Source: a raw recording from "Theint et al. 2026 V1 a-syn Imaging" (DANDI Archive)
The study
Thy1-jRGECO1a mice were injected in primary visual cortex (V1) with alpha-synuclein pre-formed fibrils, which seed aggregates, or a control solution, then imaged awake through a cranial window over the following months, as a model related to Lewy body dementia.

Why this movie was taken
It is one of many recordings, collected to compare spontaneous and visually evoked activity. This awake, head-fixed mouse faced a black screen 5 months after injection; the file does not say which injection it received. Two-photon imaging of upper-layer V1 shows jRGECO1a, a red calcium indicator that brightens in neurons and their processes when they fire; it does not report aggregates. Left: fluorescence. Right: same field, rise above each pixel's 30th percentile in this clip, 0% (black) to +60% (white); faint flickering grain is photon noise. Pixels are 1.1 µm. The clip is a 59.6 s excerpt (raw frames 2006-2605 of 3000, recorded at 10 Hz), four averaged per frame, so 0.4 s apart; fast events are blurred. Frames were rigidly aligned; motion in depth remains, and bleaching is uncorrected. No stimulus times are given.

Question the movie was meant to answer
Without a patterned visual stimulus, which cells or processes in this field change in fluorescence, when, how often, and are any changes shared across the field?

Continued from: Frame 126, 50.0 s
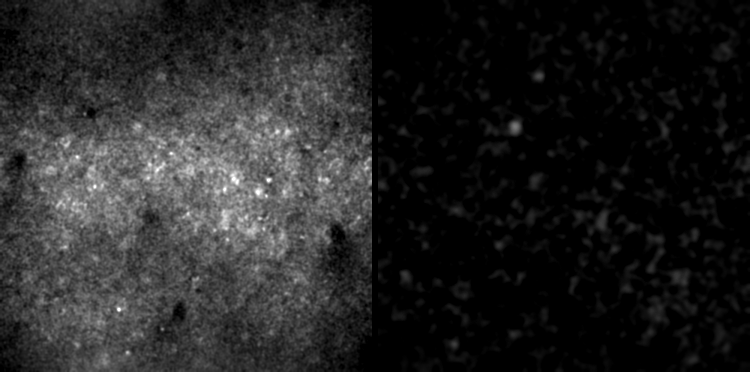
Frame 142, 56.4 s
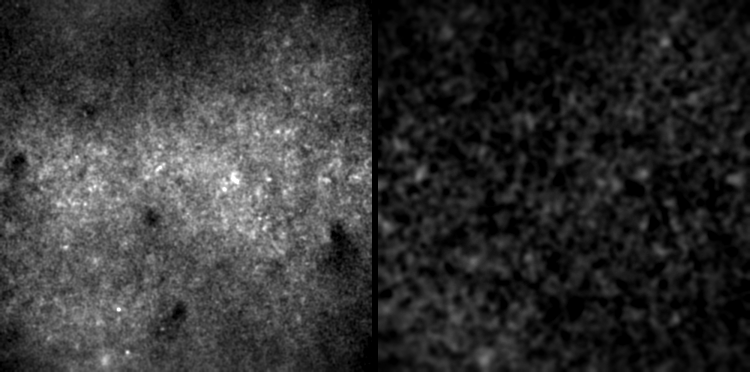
The circuit passes through another lull in which single neurons fire in turn, then receives a shared rise that recruits few of them strongly. The repeatedly active neuron beside the lower vessel fires again from 50.4 s, peaking at 51.2 s with its soma bright in raw fluorescence and leaving a dimmer residue at 52.0 s. Another source above and left of the cluster is active from 52.0 to 52.8 s. At 52.8 s a small neuropil rise of about 4% brings two strong sources, one below the cluster and one left of it. Their residues are the two weak sources left at 53.2 s, when almost all neuropil is below baseline.

As the neuropil partly recovers, one neuron left of the cluster fires at 54.4 s, in one frame only, and a different one left of the lower vessel at 54.8-55.2 s, where a source was also active at 34.4 s.

From 55.6 s the neuropil climbs gradually to about 5% at 56.4 s, most in the lower left, with only faint compact sources. Widespread synaptic or axonal input is the probable cause.

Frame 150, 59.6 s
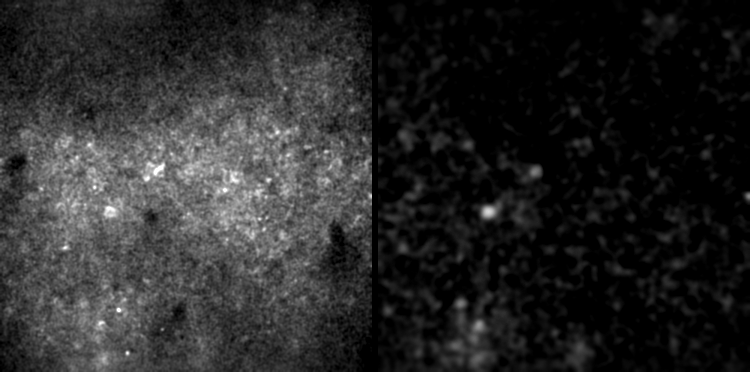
The clip ends with its clearest case of local firing outlasting shared input. The neuropil dips at 57.2 s, rises again to about 7% at 57.6 s with few compact sources, then neurons across the left and central field light up together at 58.0 s. By then the upper field has already fallen, while the lower left is at its highest, about 11%; most of the rest is near baseline by 58.4 s. These cells follow separate courses. One above the central cluster peaks first and fades over about a second. The neuron left of the cluster saturates from 58.4 to 59.2 s. Its lower-left neighbour starts as a small spot beside the soma at 58.0 s, becomes a ring with short processes at 58.4 s, and saturates at 58.8-59.2 s, perhaps calcium appearing first in a proximal dendrite, or in an adjacent cell. A lower-left pair dims gradually.

All stay in place in raw fluorescence. Signals lasting three frames in so fast a sensor mean sustained firing. At 59.6 s the left-of-cluster neuron drops sharply, as clearance predicts once firing stops, and its neighbour dims back to a ring, the form of cytoplasm around a nucleus without sensor. Fine puncta soften slightly at 58.8 s, too little to account for these bursts.

The circuit thus repeats shared rises that only sometimes recruit strong, staggered firing; their cause remains unknown.

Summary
Upper-layer V1 pyramidal neurons receive recurrent and long-range input. Their spikes admit calcium, which brightens jRGECO1a in somata and neuropil; in Thy1-jRGECO1a mice the signal halves in 0.11-0.18 s (PMC6181368), so each frame follows firing closely. With only a black screen, this circuit alternated between lulls and field-wide neuropil rises, clearly at 7.6, 10.8, 15.6, 18.0-20.4, 35.6, 39.2-40.4, 47.2-47.6, 49.2-49.6 and 56.4-58.0 s, with weaker ones between. Most lasted about a second or less; the largest, at 18.0-20.4 s, reached 15%, lasted over two seconds and left the lower field first. Some recruited many compact sources (10.8, 18.4-19.6, 35.6, 58.0 s); others recruited few strongly (18.0, 39.2, 56.4 s). Single neurons also fired while the neuropil was low, as at 33.6, 43.6, 46.4 and 51.2 s. Several bursts outlasted a shared rise, notably in the central cluster (36.0-36.8 s) and left of it (58.4-59.2 s). Common synaptic or axonal input, perhaps tied to arousal or movement, probably sets the background, while local drive selects which cells fire. Somatic rings that appear and vanish are what firing cells look like with a sensor kept out of the nucleus. Fine bright puncta, probably lysosomes, kept nearly constant contrast, so depth shifts were small.

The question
The movie answers this in good part. Sparse, soma-sized sources changed throughout, usually for 0.4-2 s and mostly in turn. A few sites recurred: one beside the lower vessel in about 14 episodes, one left of the cluster in 10-15, and a central-cluster cell in about 12, mostly weak. Sparse activity is plain at 0.0, 33.6 and 59.6 s. Changes were also shared: about 11 separate neuropil rises above 5% occurred in 59.6 s, irregularly, 2-12 s apart. During rises above 6%, about 10 compact sources stood out, against 2-4 otherwise. Cells differed in coupling: the vessel-side cell fired mostly when the neuropil was low, while the cells above and left of the lower vessel, and one left of the cluster, fired mainly during shared rises. Processes were rarely separable from somata. The cause of the shared rises and any effect of alpha-synuclein cannot be judged here.

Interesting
1. Shared rises recruited local neurons unequally (56.4 versus 58.0 s). Neuropil may report incoming axons or subthreshold dendritic calcium, with inhibition gating spikes; in other V1 recordings neuropil was far more coherent than somata (PMC5519560), and in darkness fewer excitatory cells responded to locomotion, about 28% (PMC5030095). Moderate confidence. Test: image axons and somata in separate colours, with pupil and running recorded, and silence inhibitory neurons.

2. Neurons left of the central cluster fired as neighbouring groups that took turns (40.4-40.8 s) or with staggered peaks outlasting the neuropil (58.0-59.2 s). They may share local input or connections. Low to moderate confidence, because one cell's processes could mimic neighbours. Test: volumetric imaging with a structural marker, pairwise correlations over the whole recording, then single-cell optogenetic stimulation.

3. Shared rises were not always uniform: that of 49.2 s appeared first on the left, at 48.8 s, and that of 18.0-20.4 s ended in the lower field while the upper field stayed raised. This could be a travelling wave or patchy input. Low to moderate confidence: the lead was one frame, and two cases do not establish a direction. Test: unaveraged 10 Hz frames, then faster widefield imaging with a calcium-insensitive reference.

